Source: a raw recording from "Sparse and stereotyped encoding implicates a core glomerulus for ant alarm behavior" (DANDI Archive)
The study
The authors image odour-evoked calcium signals in the antennal lobe, the brain's first smell centre, of living clonal raider ants (Ooceraea biroi). They ask how alarm pheromones are represented across its glomeruli, and how alike this is between individuals.

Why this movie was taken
It is one of many, from the general odorant set; other recordings use other odorants, alarm pheromones or paraffin oil (negative control). A 60-day-old line B worker carrying ObirOrco-QF2 and 15xQUAS-GCaMP6s expresses the calcium indicator in olfactory sensory neurons, whose axons end in the glomeruli. Ethanol (48%) is given from 2.3 to 7.3 s. Two-photon imaging of the right lobe; up is lateral, right anterior, but the picture may be rotated or mirrored. Left: fluorescence. Right: rise over the first two volumes, black 0% or less to white +273%; falls are not shown. Both panels are maximum projections of 8 of 33 planes (35-140 µm deep, 15 µm apart), so depths overlap. Sideways movement was cancelled plane by plane; bleaching was not corrected, and movement or depth drift can cause speckle, patches or bright edges at right. 40 volumes, about 1.2 s apart, 0-47.18 s; 0.385 µm per pixel. It was not chosen for its content and may be uneventful.

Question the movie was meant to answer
Does calcium in the sensory axons change with ethanol, and if so where, when and for how long?

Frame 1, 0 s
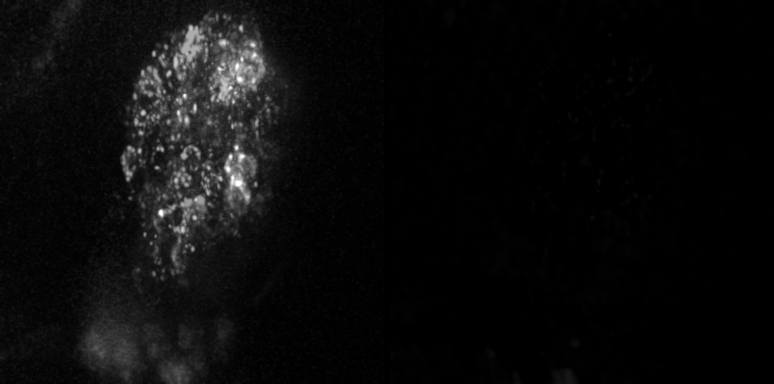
The antennal lobe is the ant's first smell centre, where axons of olfactory sensory neurons leave the antenna and end in compact synaptic balls, the glomeruli. In insects generally, neurons sharing an odorant receptor tend to converge on the same glomerulus, so an odour's identity becomes a spatial pattern of active glomeruli; clonal raider ants have roughly 500. Receptors work with the co-receptor Orco as odour-gated cation channels. Depolarisation drives spikes to the terminals, where calcium enters through voltage-gated channels and triggers transmitter release; GCaMP6s binds that calcium and brightens, decaying over a second or more. Only Orco-lineage sensory axons carry it here, so projection neurons and local interneurons stay unseen.

Before ethanol, the axons show resting fluorescence as bright puncta, probably terminals and varicosities, several outlining rounded rims that look like glomeruli. Brightness differs among them, which may reflect indicator level, axon density or resting calcium rather than activity. The hazy glow beyond the lobe is of uncertain source. The response map is nearly empty, but this volume is part of its own baseline, so that does not prove silence; faint specks are probably noise or small movement. Ethanol, arriving at 2.3 s, will test which axons respond.

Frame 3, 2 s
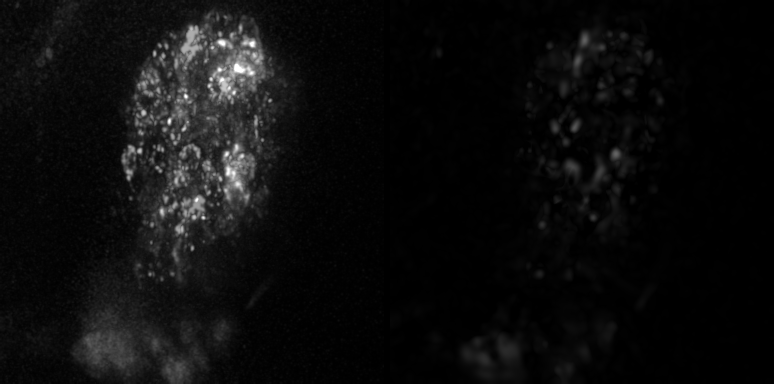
The antennal lobe probably shifted in depth just as ethanol was due, so this frame does not yet establish a calcium response in the sensory axons. This third volume should begin about 2.4 s in, barely after the stimulus opened; in comparable recordings from this species, calcium responses were not typically detected within the first five volumes (PMC11265976). The response map now shows scattered modest rises across the lobe, some in spots and short bands smaller than the rimmed glomeruli. Part of that jump is built in, because the two earlier volumes are their own baseline and this is the first that can differ from it fully.

Some of these could be the first terminals loading with calcium as ethanol-sensitive neurons fire. However, the resting puncta rearranged too, most strongly in mid-lobe; a conspicuous punctum at the medial end has faded, and the haze and a thin streak outside the lobe brightened. Calcium entry into Orco axons would not explain all that, whereas tissue movement, perhaps the ant's own, would. A true response should fill whole glomeruli and persist while ethanol flows.

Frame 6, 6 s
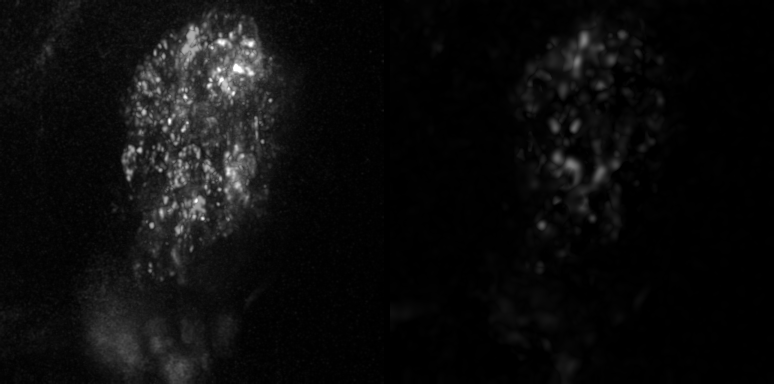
Some sensory axons may be holding raised calcium while ethanol flows, but a lasting change in lobe position is more likely. By 6 s, about 3.7 s into the stimulus, a close pair of spots, a mid-lobe crescent, the short band beside it and a streak at the lateral end still show the rises that appeared at 2 s, now mostly stronger. A spot beside the crescent emerges between 5 and 6 s. A round, ring-like patch just medial to the crescent appears at about 5 s but is already fading at 6 s.

Persistence and slow growth suit terminals firing repeatedly as GCaMP6s accumulates signal, and the fluorescence itself brightens at the crescent, the new spot and one of the paired spots. Yet the axons at the new spot are not simply a brighter version of the earlier pattern: different puncta now occupy that place, as if another depth of the lobe were entering the imaging planes. The rises outline edges and crescents rather than filled glomeruli, and the medial-anterior cluster has dimmed and softened, which also suits a depth shift. Calcium that falls within several seconds of ethanol's end at 7.3 s would favour a response; rises that stay would favour drift.

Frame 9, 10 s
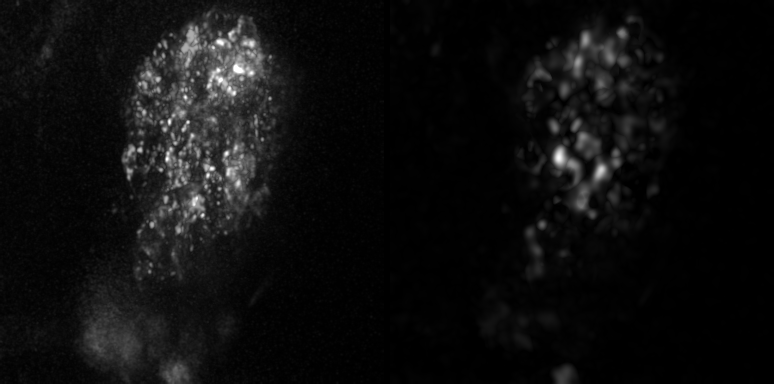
Some sensory axons may be loading with calcium late in the ethanol pulse and just after it, but the tissue moves again and makes most of the new rises suspect. The spot beside the crescent strengthens steadily, from a rise of about 55% at 6 s to nearly 200% at 10 s, about 2.4 s after the valve should have closed. Just lateral and anterior to the crescent, a compact patch appears by 7 s and is fairly evenly filled at 8 s, like a whole glomerulus; by 10 s its lateral-posterior edge is the brighter part.

The timing does not exclude odour responses, because in comparable ant recordings they were measured at volumes 9 to 14 (PMC11265976), which here begin at about 10 to 16 s. But the puncta now forming the spot were not there at rest, and the arch-shaped rim beside the patch is losing its outline. At 10 s the anterior band more than triples in one volume, the patch medial to it returns after fading by 7 s, and a chain of patches appears along the lobe's posterior-medial end. The axon texture at both medial ends of the lobe and the outside haze change in that same volume, so this sudden widespread rise is probably mostly displacement.

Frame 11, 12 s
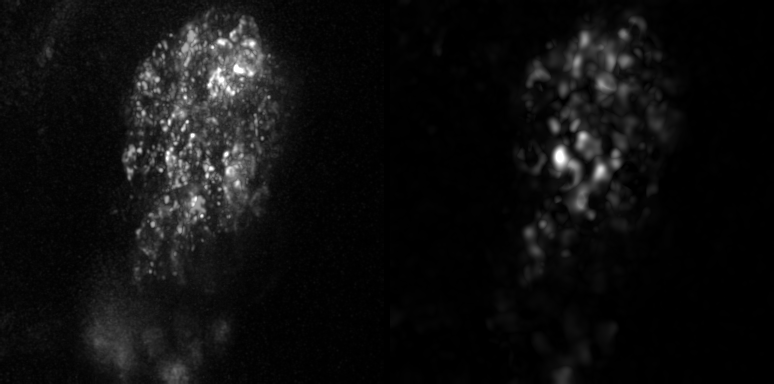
Orco axons at the spot beside the crescent may still hold rising calcium nearly 5 s after ethanol ended, because their signal climbs at both steps and by 12 s looks close to the top of the scale. The compact patch next to it gains mainly at its lateral-posterior edge, where one bright punctum climbs to about twice the rise of the rest. It therefore looks less like a whole glomerulus filling and more like a varicosity or axon branch coming into view. Lingering vapour or prolonged firing could sustain such rises; GCaMP6s decay could prolong a signal but not increase it. A slow depth drift could also do so.

The anterior band and the patch medial to it dim together at 11 s and recover at 12 s, while the crescent strengthens slightly and then eases, and the glow outside the lobe changes too. Such a quick, opposed swing suits rocking tissue better than calcium handling.

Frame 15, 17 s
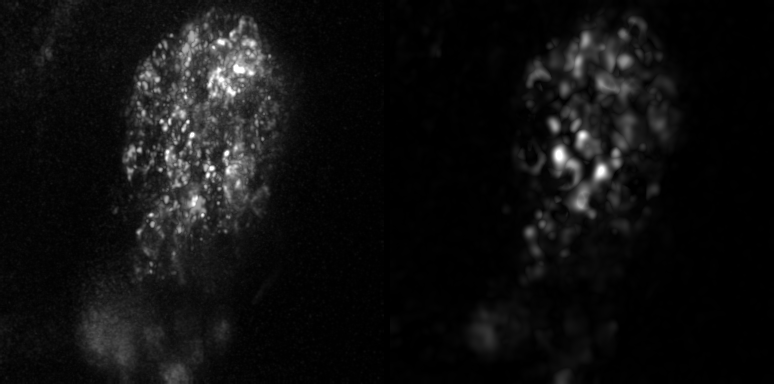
Orco axons at the spot beside the crescent have stopped gaining signal but have not recovered: it stays near the top of the scale nearly 10 s after ethanol ended, with at most slight easing by 17 s. If firing had stopped at 7.3 s, GCaMP6s should have decayed noticeably by now, so lingering vapour, prolonged firing or a lasting depth offset is needed. An offset is favoured for much of the map: the crescents and part-rings hold steady, as mismatched glomerular edges would, and the resting puncta across the lobe are now arranged quite differently from the start. The compact patch's lateral-posterior punctum grows further while the rest stays much dimmer, so this is a weak whole-glomerulus candidate.

Two adjoining, softly filled patches anterior to the compact patch have also become visible, with rises of roughly 55 to 60% by 16 s. Their filled shape suits glomeruli better than the crescents do, but so slow a rise does not by itself separate calcium from drift. The anterior band and medial patch dip at 15 s, peak at 16 s and ease again as the outside haze shifts, so tissue rocking probably continues.

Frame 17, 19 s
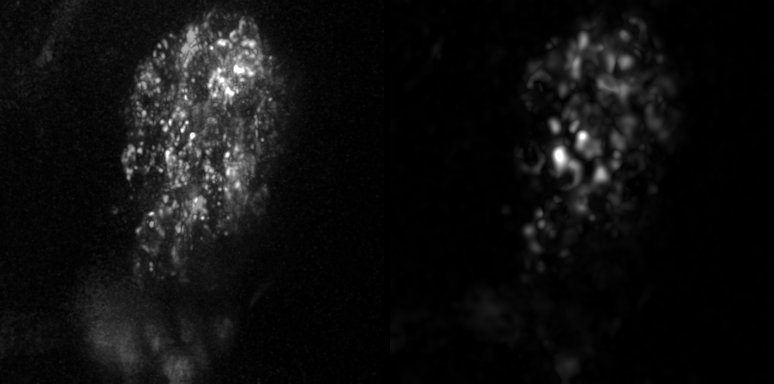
Orco axons at the spot beside the crescent still show no clear recovery almost 12 s after ethanol ended, while the anterior band and the patch medial to it lose much of their apparent rise. Both drop mainly by 18 s and stay lower at 19 s, the band shrinking to a dimmer triangle. Falling calcium could contribute, since GCaMP6s can dim noticeably over a second or two, but this pair has already dipped and recovered twice. The haze outside the lobe weakens in the map over the same interval, and bright puncta near the band also fade, so another rocking movement is the likelier cause.

The spot, crescent and compact patch barely change, the patch keeping its bright lateral-posterior edge. They may lie at depths less affected by this movement, because a volume's planes are scanned one after another. Their steadiness therefore supports neither continued firing nor a lasting offset decisively; a clean return to baseline after ethanol is still missing.

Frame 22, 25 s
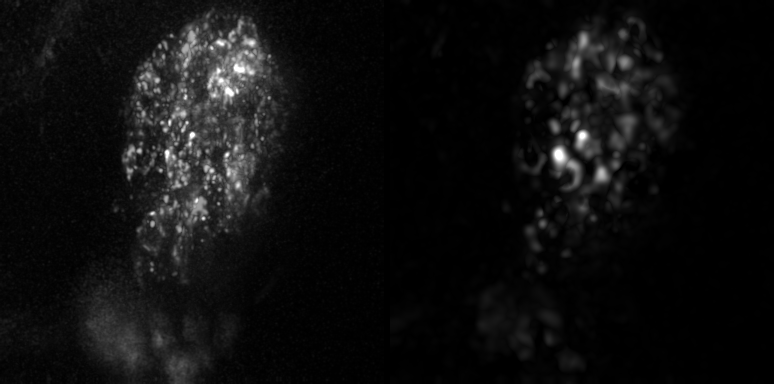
Orco axons in the anterior band and the patch medial to it go through another rise and fall long after ethanol, most likely because the tissue rocks through the imaging planes again. Both brighten by 21 s, peak at 22 s, then fade until the band is a dim triangle and the patch is nearly gone at 25 s. Spontaneous bursts of firing could produce a pulse lasting seconds, and puncta near the band brighten too. But the glow outside the lobe weakens around the peak and strengthens at 25 s, and the medial lobe changes texture at 22 s, which local calcium entry would not explain.

The spot beside the crescent narrows slightly but stays near the top of the scale about 18 s after ethanol ended, while the compact patch keeps its bright edge and the crescent becomes a little clearer. Such persistence makes GCaMP6s decay alone untenable there; a lasting displacement seems likelier than prolonged firing, though neither is excluded.

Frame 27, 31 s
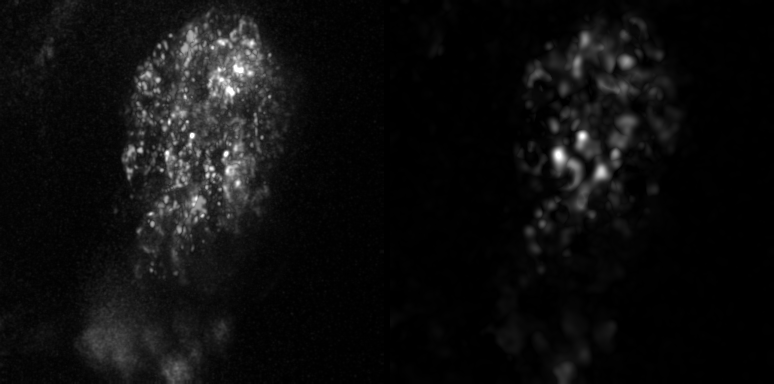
Orco axons show no new ethanol-locked response and no clear recovery. The spot beside the crescent is still bright almost 24 s after ethanol ended, but it has eased by about a sixth from its peak. The compact patch keeps its bright lateral-posterior edge. The crescent and the triangular spot that remains of the anterior band dim together at 27 s, when resting puncta across the lobe briefly look more like their starting arrangement, and both recover at 28 s. A shared dip as the tissue swings back toward its starting depth fits this better than calcium does. The triangle then strengthens gradually to 31 s.

A small spot lateral and anterior to the triangle brightens at 28 s, largely fades by 30 s and returns at 31 s, along with a punctum in the fluorescence. Brief bursts of spontaneous firing could load such terminals, but the return fills in within one volume and the same place flickered at 2 s, so a varicosity slipping in and out of an imaging plane is likelier. The continuing plateau still favours lasting displacement over sustained firing, though slow vapour clearance cannot be excluded.

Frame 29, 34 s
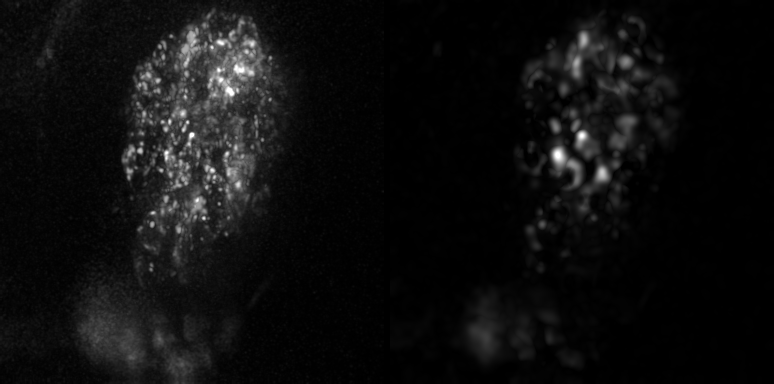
Orco axons in the anterior half of the lobe again appear to slip relative to the imaging planes, with no sign of a new ethanol response almost 27 s after the pulse. The small spot lateral and anterior to the triangle persists at 33 s, then largely fades by 34 s, together with its punctum in the fluorescence. The diffuse patch just medial to the triangular spot dims in the same step.

Reduced firing could lower calcium there, but the haze beyond the medial lobe changes shape at once and its posterior part brightens in the map, which those axons' calcium would not explain. Such repeated appearance and loss of the small spot strengthens the varicosity-displacement reading, although bursts of firing remain possible.

The spot beside the crescent, the crescent itself and the compact patch's bright edge hardly change. Movement therefore affects the lobe unevenly, and the plateau still shows no recovery that would mark a transient ethanol response.

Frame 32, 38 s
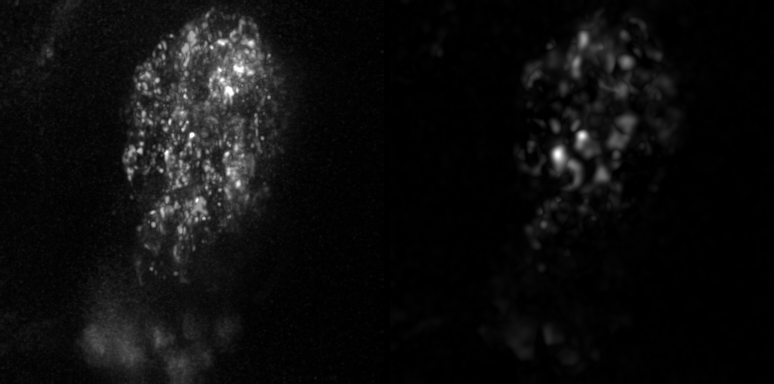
Orco axons at the triangular spot anterior to the crescent lose much of their apparent rise by 38 s, over 30 s after ethanol ended, but this is more likely tissue motion than recovery. The spot dips slightly at 35 s, rebounds at 36 s and then drops, while the diffuse patch medial to it strengthens at 36 s and nearly disappears with it. A brief burst of firing across both could give that pulse, and GCaMP6s can dim this much in a volume or so. However, the medial lobe's puncta rearrange in the fluorescence around 36 s, and the haze beyond it fades and changes shape, so the medial tissue is probably still rocking through the imaging planes.

The plateaus elsewhere now sag as well. The crescent loses about a fifth of its rise at 38 s, and the spot beside it falls at both 36 and 38 s after a small upswing at 35 s, while the compact patch's bright edge eases slightly. All remain far above baseline, so the return expected of a transient ethanol response is still missing.

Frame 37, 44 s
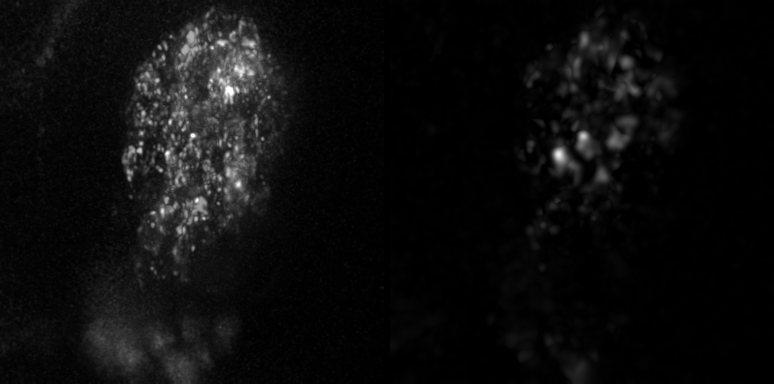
Orco axons at the crescent lose much of their apparent rise between 38 and 41 s, with the largest step at 40 s, and do not regain it by 44 s. Calcium clearance could dim GCaMP6s this quickly, but a drop more than 30 s after ethanol ended, while the adjoining spot stays bright, is hard to read as delayed recovery. A glomerular rim slipping back toward its baseline depth is likelier, because resting puncta across the lobe return partway to their starting arrangement at the same time and the map as a whole grows dimmer.

The triangular spot rebounds at 39 s, dims at 40 s and then stays at a lower level, while a faint streak outside the lobe appears at 39 and 41 s, consistent with continued tissue motion. The compact patch's bright edge eases by 44 s and the rest of it does not brighten. The adjoining spot has now eased to about three quarters of its peak, in which bleaching may share, and shows no clear return to baseline, so a transient ethanol response remains unproven.

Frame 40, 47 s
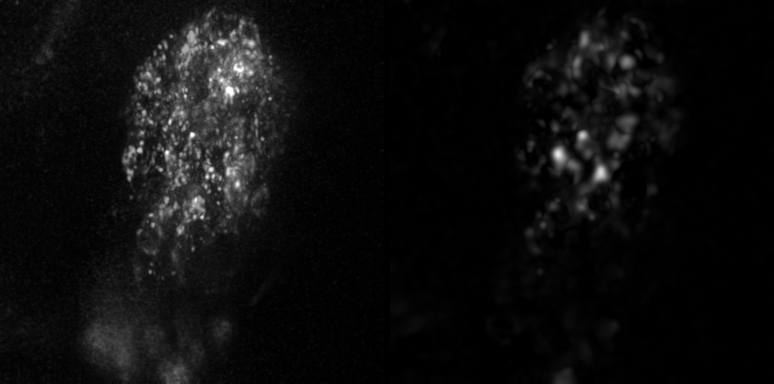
Orco axons at the triangular spot show their largest apparent rise since 36 s, almost 40 s after ethanol ended, most likely because tissue is still rocking through the imaging planes. The spot brightens at 45 s, dims at 46 s and nearly triples at 47 s, when the diffuse patch medial to it also returns. A spontaneous burst of firing could load both groups of terminals with calcium. However, the thin streak outside the lobe is clearest at 45 and 47 s, while the outside haze swells in the map at 46 s, so structures beyond these axons move to the same rhythm.

The spot beside the crescent ends about 30% below its peak rise, a slow easing in which bleaching and drift may both share. Its growth during and just after ethanol leaves an odour response possible, but without a return to baseline, and with such movement, this recording establishes neither a responding glomerulus nor a response duration, nor does it show that the axons were silent.

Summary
Olfactory sensory axons carry odour signals from the antenna into glomeruli. Odour-gated receptor channels containing Orco depolarise the neurons, spikes open calcium channels at the terminals, and GCaMP6s reports that calcium. At 0 s the axons showed resting puncta, some outlining glomerular rims. At about 2.4 s, as ethanol was due, puncta rearranged, haze outside the lobe changed and scattered rises appeared, so the tissue probably moved in depth. From 5 to 15 s the spot beside the crescent grew to a rise of about 250%, while different puncta replaced those seen there at rest. A compact patch filled fairly evenly at 8 s, but from 10 s one edge punctum outgrew the rest. The spot then eased slowly, ending about 30% below its peak. The anterior band, later a triangle, and the patch medial to it rose and fell together until 47 s as outside structures changed. The crescent dropped between 38 and 41 s, when the lobe's puncta returned partway to their starting arrangement. Lasting displacement plus rocking explains most of this; some ethanol-evoked calcium may lie beneath it.

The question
Partly at best: the movie shows candidate sites but does not establish a calcium response to ethanol. The spot beside the crescent and the compact patch grew at a plausible time (6-15 s). Against them, the resting pattern at the spot was replaced rather than brightened, the patch became a point, and neither returned to baseline by 47 s. Neither rise recurred near the same place in a second ethanol trial of this ant. There, a compact glomerulus in the posterior lobe filled at 5 s, peaked at 6 s near 65%, was half gone by about 12 s and near baseline by about 18 s, which is what a transient response should look like; nothing like it was seen near that site here. The crescent, band and lateral streak did rise and stay up in that trial, and hardly rose in an isopropanol trial, so a slow response or a repeated drift is possible. Matching between trials is approximate. Duration cannot be measured; falls are hidden, the baseline is two volumes, and the axons were not shown to be silent.

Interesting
First, axon puncta outline several glomeruli around darker centres, clearest at 0 s. Sensory terminals may concentrate in an outer shell, as for one class of honeybee olfactory axons, whose branches keep mainly to the outer regions of glomeruli (PMC4148592). I am moderately confident of the pattern, less of its meaning, because depths overlap. Single-plane stacks with synaptic and projection-neuron labels would test it.

Second, two adjoining softly filled patches, anterior to the compact patch, are visible by 16 s and last to the end; the more medial one is strongest near 44 s, when most other rises have faded. Neighbouring glomeruli may load slowly with calcium, but drift is at least as likely. Longer baselines, repeated ethanol and paraffin-oil trials, and a calcium-insensitive reference fluorophore would separate these.

Third, abrupt rearrangements of the lobe at about 2, 10 and 16 s leave its puncta far more altered than in the same ant's isopropanol trial. The ant may have contracted head or antennal muscles, although its antennae were probably restrained and the airflow kept nearly constant, as in a related study (PMC11265976); haemolymph pumping could add to the rocking. The link to ethanol is a weak guess, since the first two volumes define the baseline and so exaggerate the change at 2 s. Simultaneous body video or muscle recording, with paraffin-oil controls, would test it.

